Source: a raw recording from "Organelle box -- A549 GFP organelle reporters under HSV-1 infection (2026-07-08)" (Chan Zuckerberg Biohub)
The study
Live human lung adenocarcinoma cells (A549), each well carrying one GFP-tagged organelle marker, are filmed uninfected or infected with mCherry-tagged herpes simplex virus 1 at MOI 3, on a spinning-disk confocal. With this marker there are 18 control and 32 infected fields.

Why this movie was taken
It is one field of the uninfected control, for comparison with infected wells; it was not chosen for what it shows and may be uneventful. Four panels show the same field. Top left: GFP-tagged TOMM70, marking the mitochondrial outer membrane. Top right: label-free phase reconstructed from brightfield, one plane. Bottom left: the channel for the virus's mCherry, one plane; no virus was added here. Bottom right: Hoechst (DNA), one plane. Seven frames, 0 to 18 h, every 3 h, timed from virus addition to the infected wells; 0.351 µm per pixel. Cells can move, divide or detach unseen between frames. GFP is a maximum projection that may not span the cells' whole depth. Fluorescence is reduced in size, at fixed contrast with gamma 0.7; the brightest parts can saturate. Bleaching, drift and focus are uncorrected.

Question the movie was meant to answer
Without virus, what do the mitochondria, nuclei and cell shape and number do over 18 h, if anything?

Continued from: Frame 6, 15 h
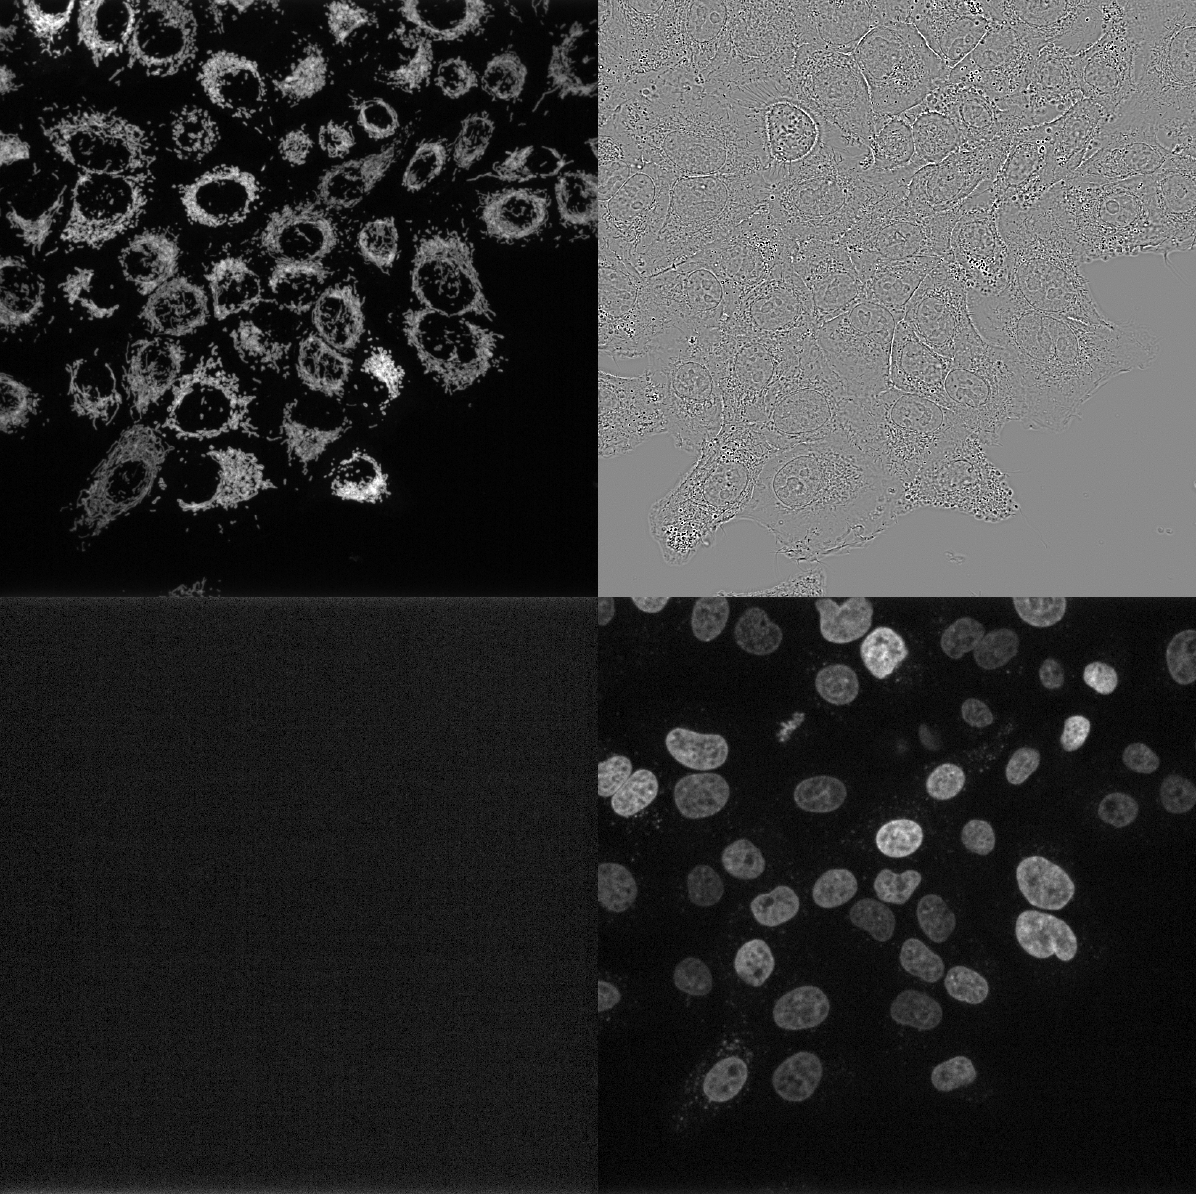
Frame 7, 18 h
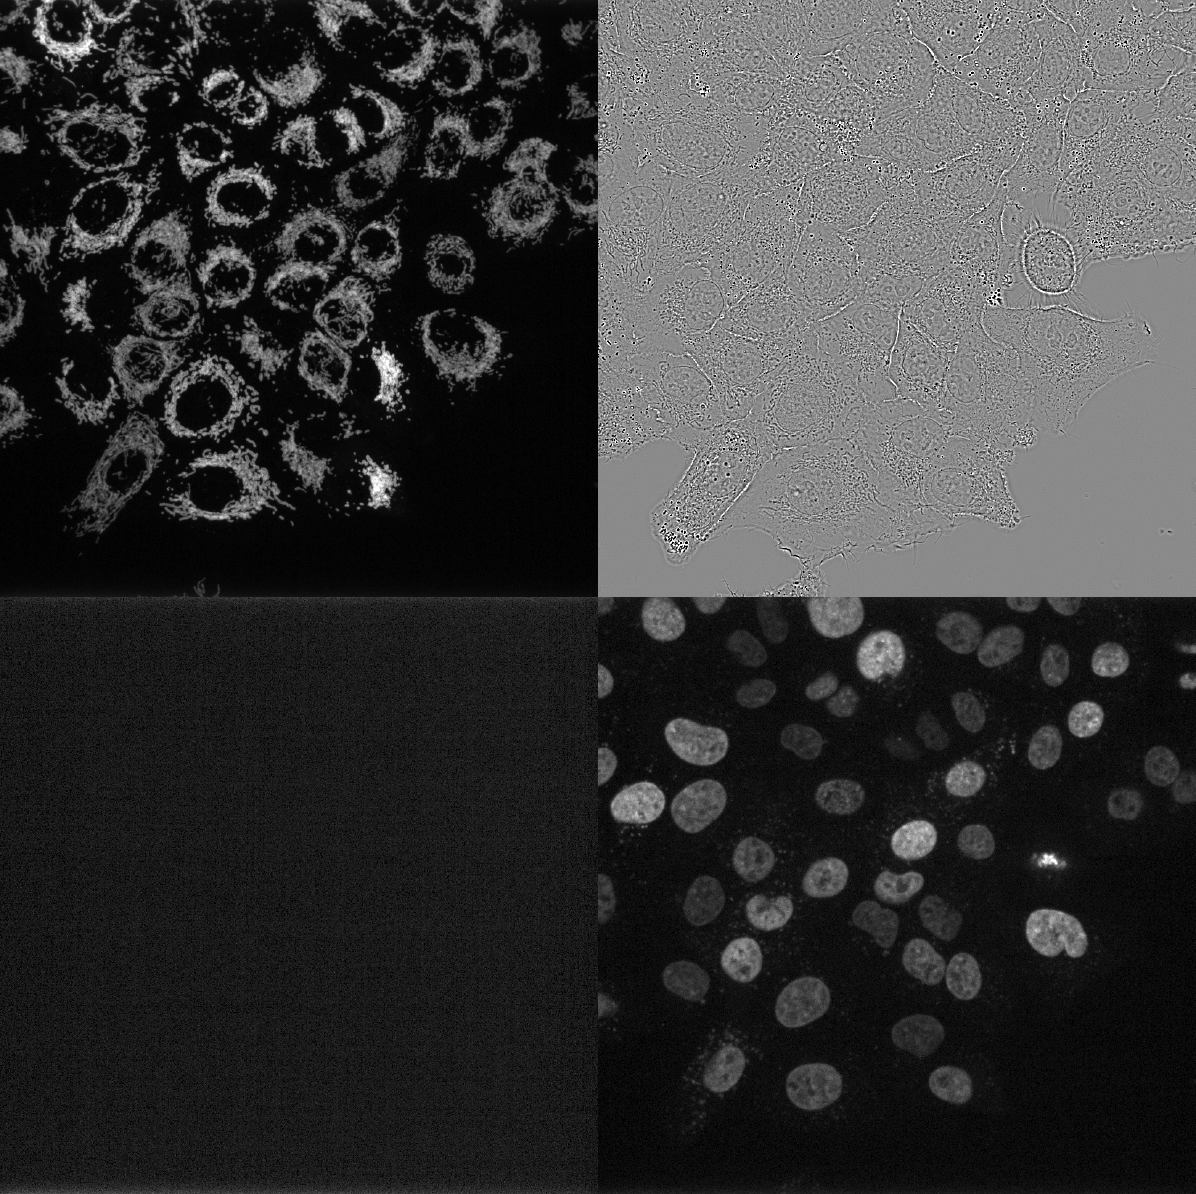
The uninfected cells are still dividing at the last time point. The metaphase-like cell of 15 h has probably finished, and a large dim nucleus near it, toward the top edge, has apparently divided too: four small, dim nuclei now occupy the space of those two parents, though which belongs to which is uncertain. Beside them, a round nucleus has apparently given way to an adjoining pair, each in a compact mitochondrial ring. At the open right edge, the upper of two large neighbours has rounded up on retraction fibres and aligned its chromosomes into a bright plate, with mitochondria ringing a clear centre, probably the spindle region. Two compact DNA masses at the field boundary may be another separating pair.

Mitochondria are also being repositioned in interphase: a large lower-edge cell now wraps its formerly one-sided network around the nucleus. The bright daughters remain heaped, so theirs is a lasting arrangement, its cause unresolved.

Over 18 h, about 35 nuclei became roughly 55, mostly through division, with some probably migrating into view. Without virus, mitochondria stay networked in most cells, differ in length between cells both before and during mitosis, and no death is evident.

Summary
These uninfected A549 cells behave as a growing, spreading epithelial island. At 0 h they form a loose sheet of about 35 nuclei in interphase, with mitochondria arranged as filaments or rings around them. New nuclear pairs appear at 3 and 6 h, and the main internal gap in the sheet narrows, then closes by 15 h. At 9 h three neighbours are in mitosis: two hold metaphase-like plates and one is separating its chromosomes and furrowing. All three have produced interphase daughters by 12 h. Division continues at 15 h and 18 h, when another cell at the open edge carries a bright plate.

Mitochondria follow this cycle. They gather inside rounded cells, are shared between the halves, and usually spread again as daughters flatten. Their length in mitosis partly follows the cell's earlier state: the furrowing cell already had short pieces at 6 h, while its filamentous neighbours stayed more tubular at metaphase. One cell did go from filaments at 9 h to short, sparse pieces while condensing at 12 h. DRP1-driven fission and microtubule transport may underlie this, but neither is observed. By 18 h about 55 nuclei are visible. In a simple calculation, that rise fits a doubling time near 27 h, although migration into the field and nuclei cut by its edge make this only approximate.

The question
Without virus, the cells proliferate, spread and survive. Their mitochondria remain networked in most interphase cells, with variable shortening around mitosis, short forms in a few interphase cells and lasting one-sided heaps in a few. Interphase nuclei mostly stay intact, and even folded ones persist without apoptotic fragmentation and look smoother by 15–18 h.

The movie answers the question clearly for growth and overall morphology: 0 and 18 h show the increase, 9, 15 and 18 h show mitosis, and 12 h shows completed divisions. It answers only partly for exact division counts, death rate and mitochondrial dynamics, because 3 h gaps hide events and detached cells could be missed. TOMM70 does not report function. One field cannot show typical control behaviour or any effect of infection.

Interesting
1. Three neighbours divide together at 9 h, beside a fresh daughter pair. They could be related cells that kept similar cycle timing, or this could be chance. The clustering is clear; its cause is not. Lineage tracking at 5–10 min intervals with a FUCCI reporter, compared with shuffled cell positions, would test it.

2. The bright daughters of the furrowing cell keep their mitochondria heaped on the island's outer side at 15–18 h. The lower one faces open substrate, the upper one a neighbour's flattened margin. Mitochondria may be supporting edge protrusion, as proposed for tumour cells that move mitochondria to the cell cortex (PMC5187409), or simply following the centrosome. I am fairly sure of the position but not of its function. Centrosome and microtubule labels, with Miro1 depletion, would help.

3. The granule-rich cell at the lower edge shows no division and has Hoechst-positive specks outside its nucleus, faint at 0 h and clear from 3 h through 18 h. It is not unique: similar specks lie around another nucleus already at 0 h and around many cells by 18 h. They could be dye in acidic or lamellar-body-like granules, mitochondrial DNA, or mycoplasma. The specks are clear, their identity unknown. LysoTracker, a mitochondrial DNA label and mycoplasma PCR would separate these.

